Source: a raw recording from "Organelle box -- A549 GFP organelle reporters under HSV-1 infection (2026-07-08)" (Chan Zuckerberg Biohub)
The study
Live A549 human lung adenocarcinoma cells, each well carrying one GFP-tagged organelle marker, are filmed uninfected or infected with mCherry-tagged herpes simplex virus 1 (HSV-1) at MOI 3. With this marker there are 18 uninfected fields (wells A3, D3) and 32 infected fields (B3, C3).

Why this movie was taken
It is one uninfected control field among many, not chosen for what it shows, and may be uneventful. Top left: GFP-tagged TOMM70, marking the mitochondrial outer membrane (maximum projection, which may not span the cells' whole depth). Top right: label-free phase reconstructed from brightfield. Bottom left: the virus's mCherry channel; no virus was added to this well. Bottom right: Hoechst (DNA). The last three are single planes. Spinning-disk confocal, 0.351 µm per pixel; 7 frames, at 0, 3, 6, 9, 12, 15 and 18 h after virus was added to the infected wells. Cells can move, divide or detach unseen between frames. Fluorescence is shown at fixed contrast with gamma 0.7; the brightest parts can saturate. Bleaching, drift and focus are not corrected. Fields of one well may overlap and are not independent replicates.

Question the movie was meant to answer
Without virus, what do the mitochondria, nuclei and overall appearance of these cells do over 18 h, as a baseline for the infected wells?

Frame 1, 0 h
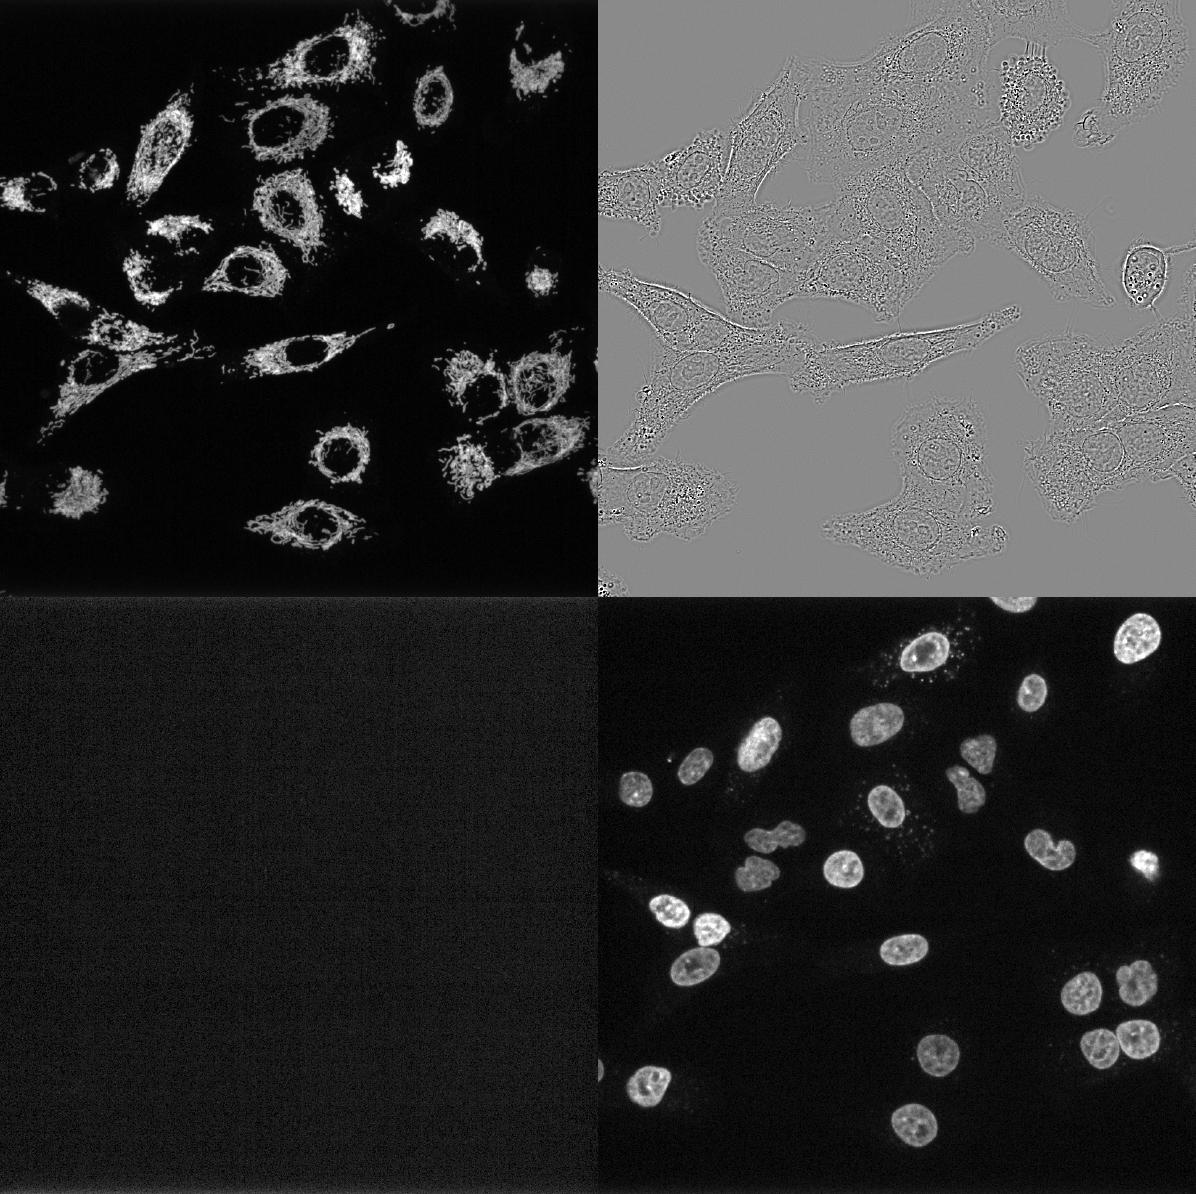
These A549 cells are uninfected lung-derived epithelial cancer cells, attached and spread in subconfluent islands with free space to migrate and divide into. TOMM70, an import receptor on the mitochondrial outer membrane, traces organelles that normally fuse, divide and travel along microtubules, supplying ATP and hosting antiviral signalling. In other work, HSV-1 elongates mitochondria and draws them toward the nucleus (PMC11045090), so this well will show what 18 h of culture and imaging does without it.

At the start, most cells look healthy: their mitochondria form dense, mostly tubular networks around oval nuclei, with threads reaching into the tapered ends of elongated cells. Several cells instead pack their mitochondria on one side of the nucleus. Some of these have lobed or kidney-shaped nuclei, and in one the mitochondria cluster near the notch, perhaps where the centrosome gathers microtubules. The cells therefore already differ before any time has passed.

No cell is clearly in mitosis. One rounded cell near the edge of the field has a small, bright, compact nucleus and clumped mitochondria, but it is still tethered by a process; it may have retracted, be entering mitosis or be dying, and one time point cannot tell. Fine Hoechst specks surround a few nuclei, possibly mitochondrial DNA or dye held in lysosomes. The mCherry channel shows only background, as expected without virus.

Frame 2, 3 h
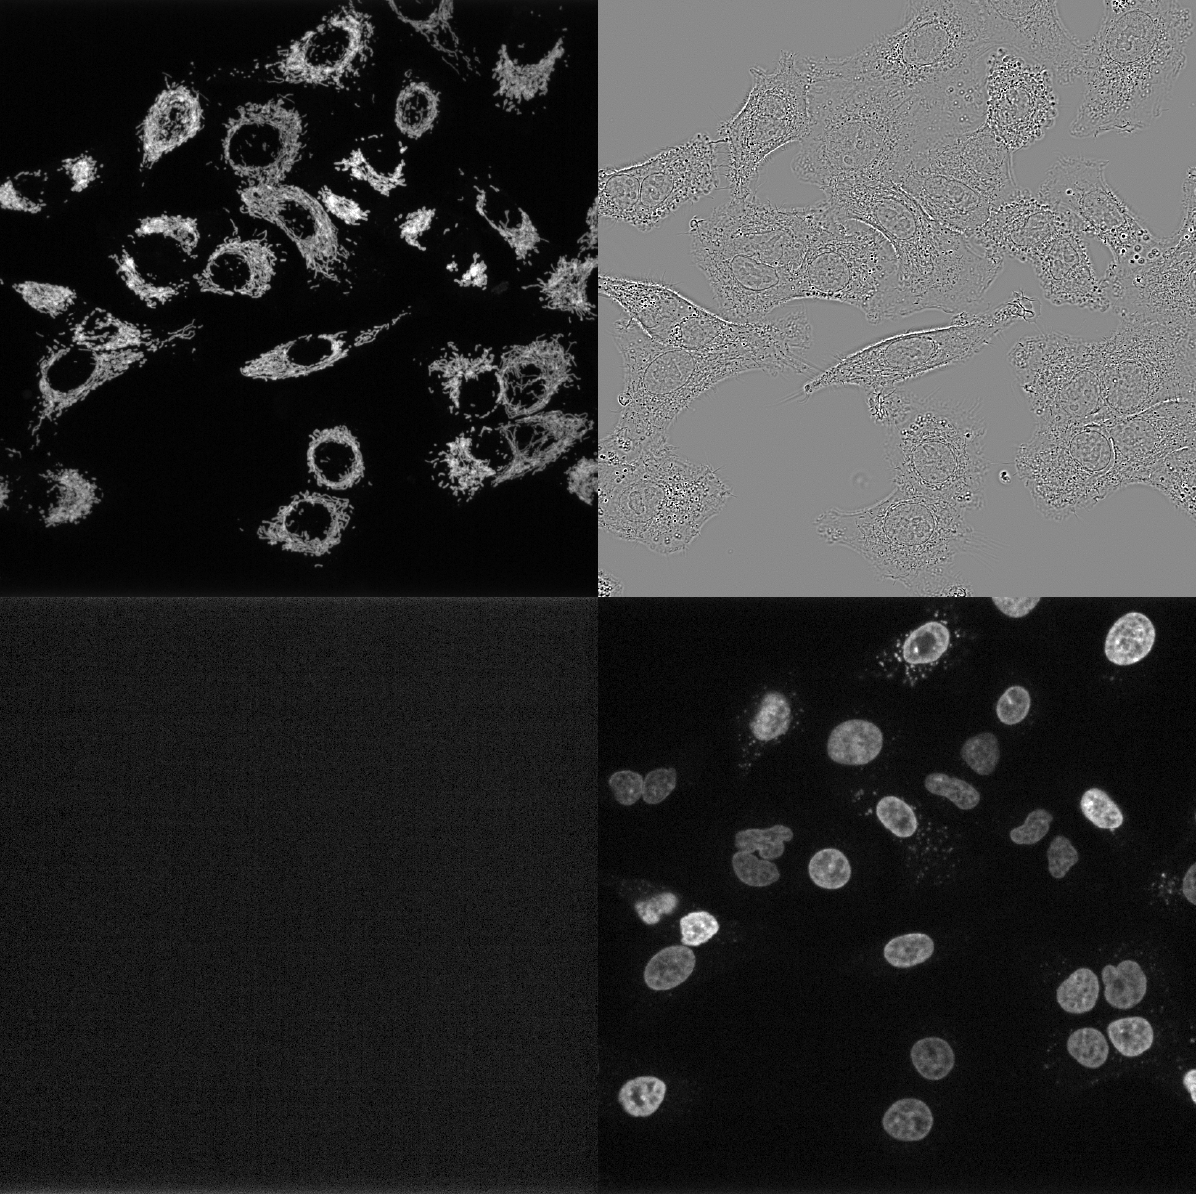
The cells spend these 3 h migrating and reshaping, while their mitochondria stay largely tubular. In the elongated cell in the middle of the field, short mitochondria now line up along the narrow process, consistent with transport along microtubules. In a neighbouring island, one cell's network has stretched along its longer axis.

The rounded cell has probably respread: about 25 µm away, toward its neighbour, lies an attached, spread cell with a similarly bright but larger, smoother oval nucleus and thread-like mitochondria. That argues against death, though the unseen interval means replacement cannot be excluded.

Beside it, two smaller, dim nuclei lie where a single notched nucleus was, each with mitochondria on its outer side. A division completed between frames fits best, since mitosis usually takes about an hour, but no spindle stage was caught and nuclear splitting is possible. A close pair need not mean recent division, however: in the upper-left island two nuclei that were about 22 µm apart have come into contact, and mitochondria that ringed one of them now lie on the pair's outer sides. Lopsided mitochondria can therefore arise without mitosis, and they and lobed nuclei belong to this baseline. mCherry remains at background.

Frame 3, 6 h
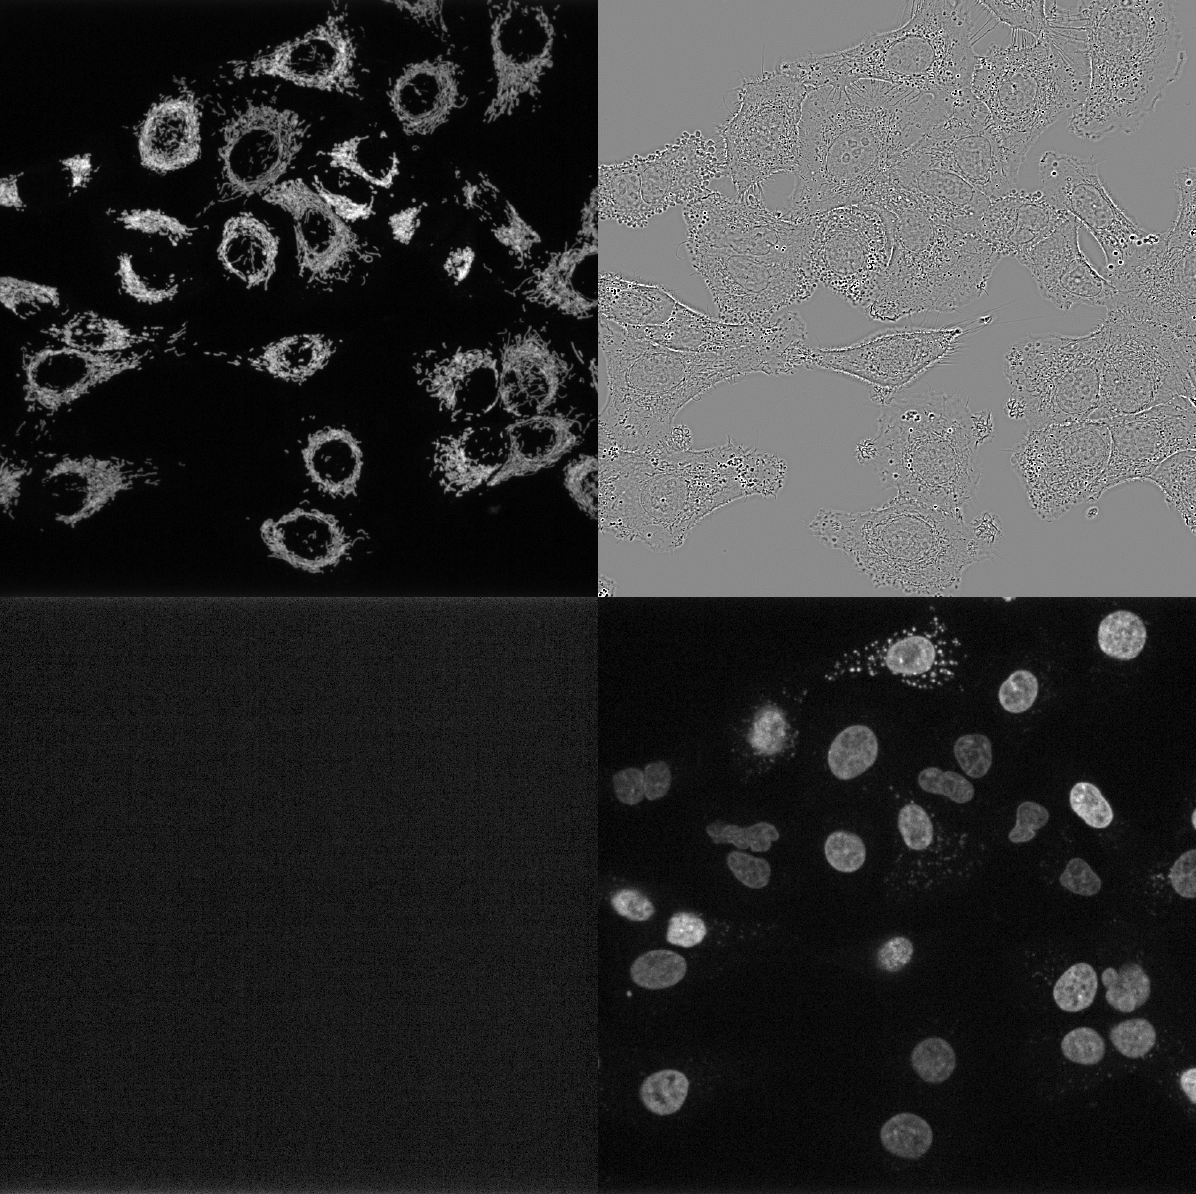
The cells mostly migrate and reshape in these 3 h, with mitochondrial layout following cell shape. The middle cell shortens: mitochondria have left its right-hand process and now trail in single file through the opposite one, toward the neighbouring island. Its nucleus has also become smaller and more granular, from about 200 to 150 µm² in the imaged plane, so this may be retraction before mitosis as well as a shift in polarity with mitochondria moved along rearranged microtubules. In the lower left cell, threads extend into a newly advanced lobe. A compact cell in the upper island flattens, and its nucleus and network broaden with it.

The two small dim nuclei have moved further apart, which favours division over nuclear splitting. In one of them the mitochondria now sit on the side facing its presumed sister, so outer placement is not fixed. Other close pairs persist, so some may be binucleate.

Hoechst specks look brighter around one upper nucleus, possibly dye held in lysosomes, but a single plane cannot separate accumulation from specks moving into focus. Clusters of vesicles lacking visible TOMM70 or Hoechst signal appear at several cell edges, perhaps blebs or shed membrane. Both occur without virus; mCherry stays at background.

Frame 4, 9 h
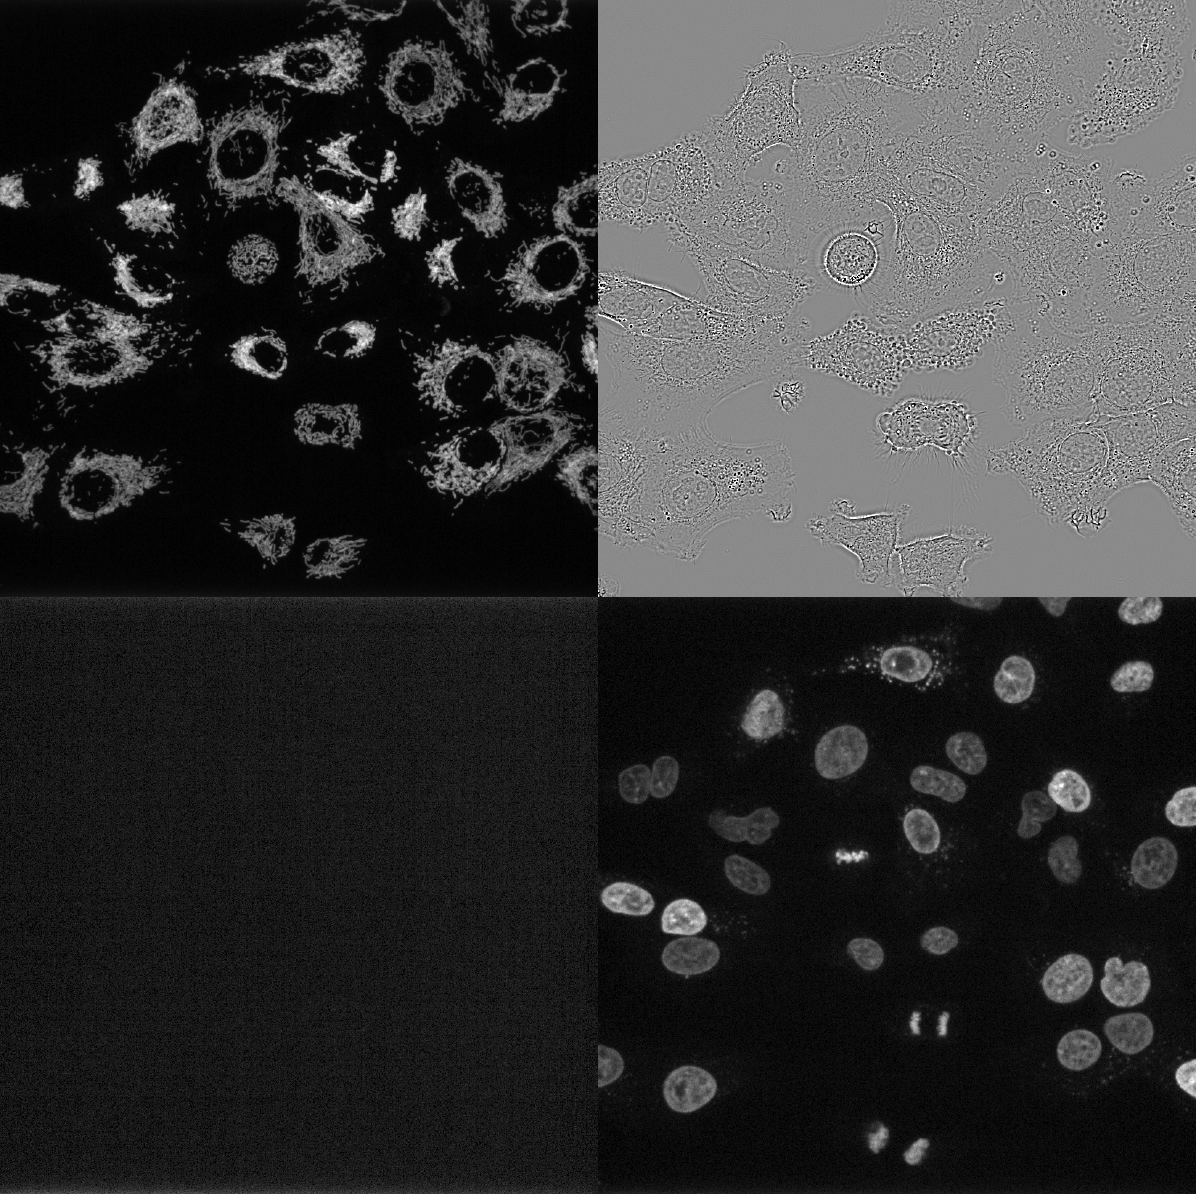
Several cells go through mitosis in this interval. The rounded cell in the middle island is in metaphase, with its chromosomes in a single plate and its mitochondria short and dispersed. Lower down, a cell in late anaphase has two parallel chromosome sets and is pinching at the waist; its mitochondria surround an emptier centre, probably the spindle region. The lowest cell has become two spreading daughters with small, still condensed nuclei and tubular mitochondria. The middle cell has also divided, and so has a cell at the upper right edge, whose large nucleus of about 260 µm² has been replaced by two of roughly 140–160 µm². In other work, mitotic kinases activate the fission protein Drp1, and short mitochondria favour equal inheritance, whereas G1/S cells hold extended networks (PMC8186483).

The middle cell's daughters, their nuclei decondensed, pack mitochondria on their outer sides, consistent with a link between lopsided layout and recent division. The upper right daughters do not match it: the fully visible one has mitochondria around its nucleus as well as in an outer mass.

Thus rounding and fragmented mitochondria also occur without virus. mCherry stays at background.

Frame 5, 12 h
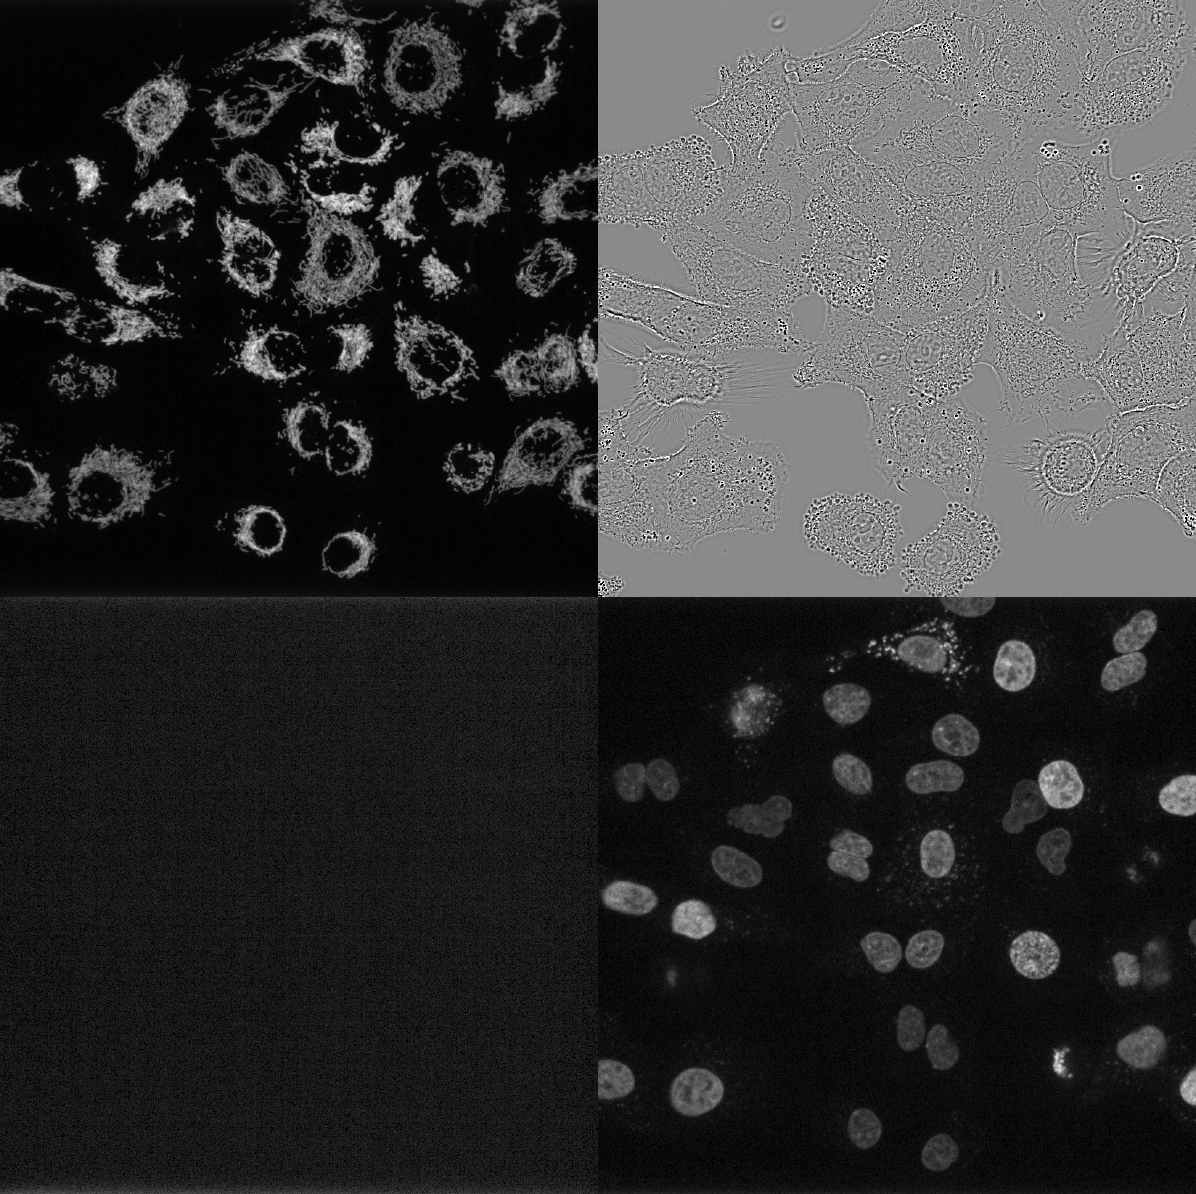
The cells keep proliferating, and those in mitosis at 9 h have returned to interphase. The late-anaphase cell has produced two decondensed nuclei, each with a crescent of mitochondria on its outer side, possibly because the spindle pushed them outward. The lowest daughters have flattened, and mitochondria encircle their nuclei. The metaphase cell has respread with two nuclei pressed together and mitochondria threading between them. Its sisters may be in close contact, or cytokinesis may have failed.

The large-nucleus cell above it also appears to have divided, as does the cell with the deeply notched nucleus in the four-cell island, which now holds two small nuclei at different depths. In both pairs mitochondria surround or overlie the nuclei, so lopsidedness is not an obligatory result of division.

Three more cells round up on retraction fibres. One, probably in prometaphase, has condensed chromosomes and short peripheral mitochondria. Another has two small chromatin masses, probably anaphase or telophase, yet its mitochondria remain thread-like, so mitotic fragmentation varies. The third, with sparse mitochondria and out-of-focus DNA, cannot be staged. A fourth, still spread, has a large, coarsely speckled nucleus and may be in prophase.

Perinuclear Hoechst specks look stronger in a few cells despite background mCherry, though focus may contribute.

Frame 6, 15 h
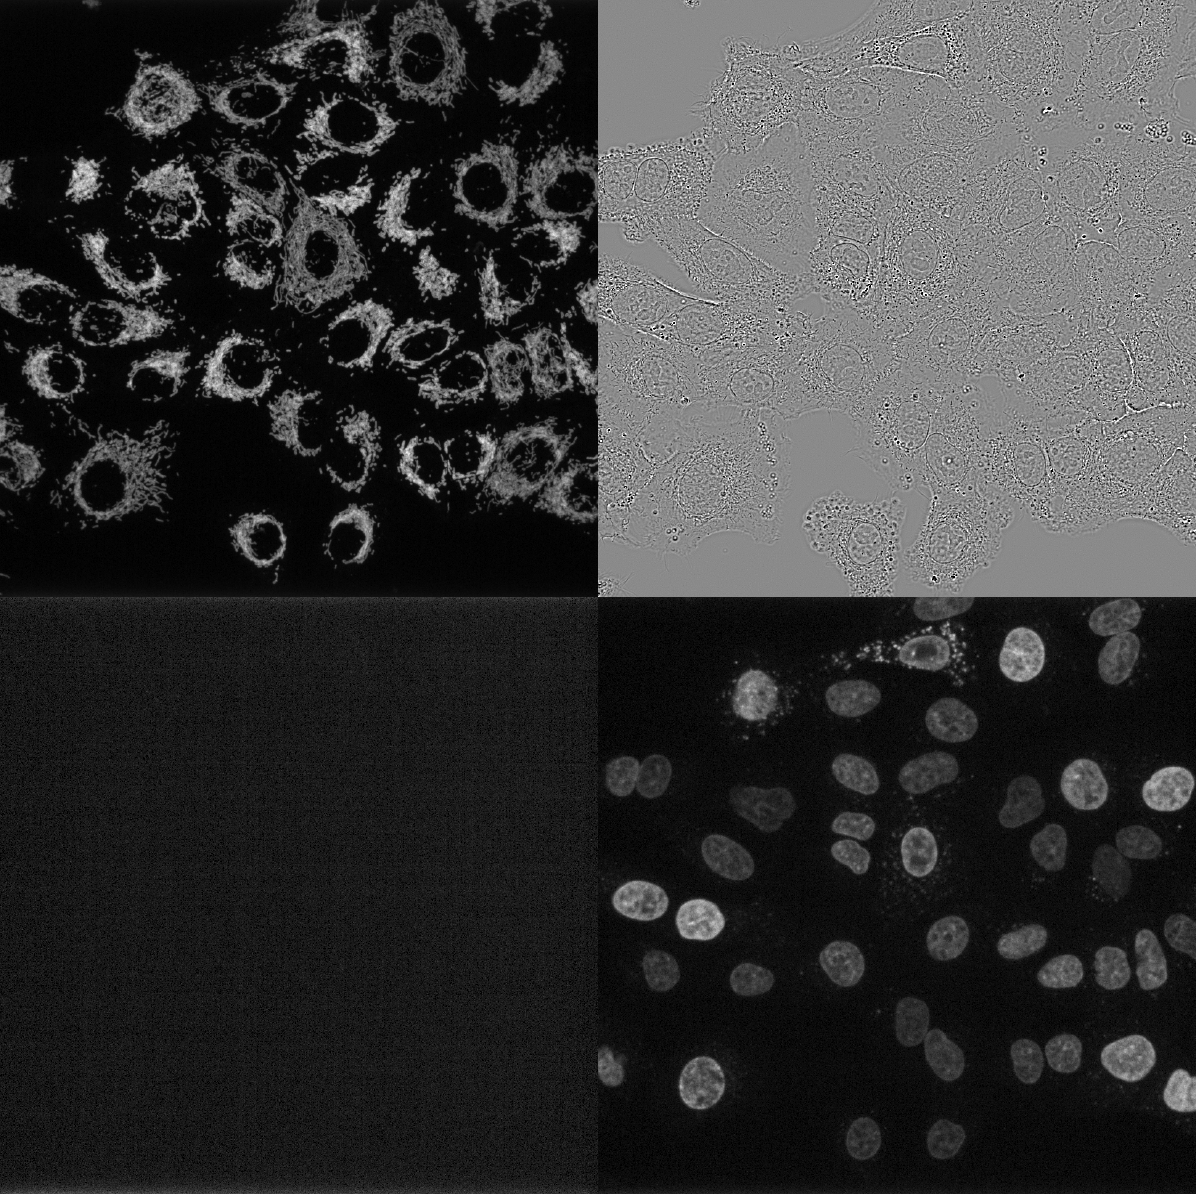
The dividing cells finish mitosis and the population keeps growing, so the culture is still healthy at 15 h. All three cells rounded at 12 h have respread as pairs with decondensed nuclei, including the one that could not be staged, which was therefore most likely mitotic. The cell with coarsely speckled chromatin in the four-cell island also has two nuclei where there was one, as expected if it was in prophase. No cell is clearly in mitosis now.

The metaphase cell's two pressed-together nuclei have separated, each with its own mitochondria, which favours completed cytokinesis over failure. The middle cell's daughters have migrated well apart yet still pack mitochondria on their outer sides, so lopsidedness can last at least 6 h. The new daughters vary from one-sided to nearly encircling, with mitochondria largely tubular, consistent with networks re-forming after mitosis.

Elsewhere a lopsided layout relaxes without division: in the left-hand island, a cell whose mitochondria lay in a patch beside its folded nucleus now has them most of the way round it.

Spreading cells fill much of the free space. Hoechst specks persist around the upper nucleus, and mCherry stays at background.

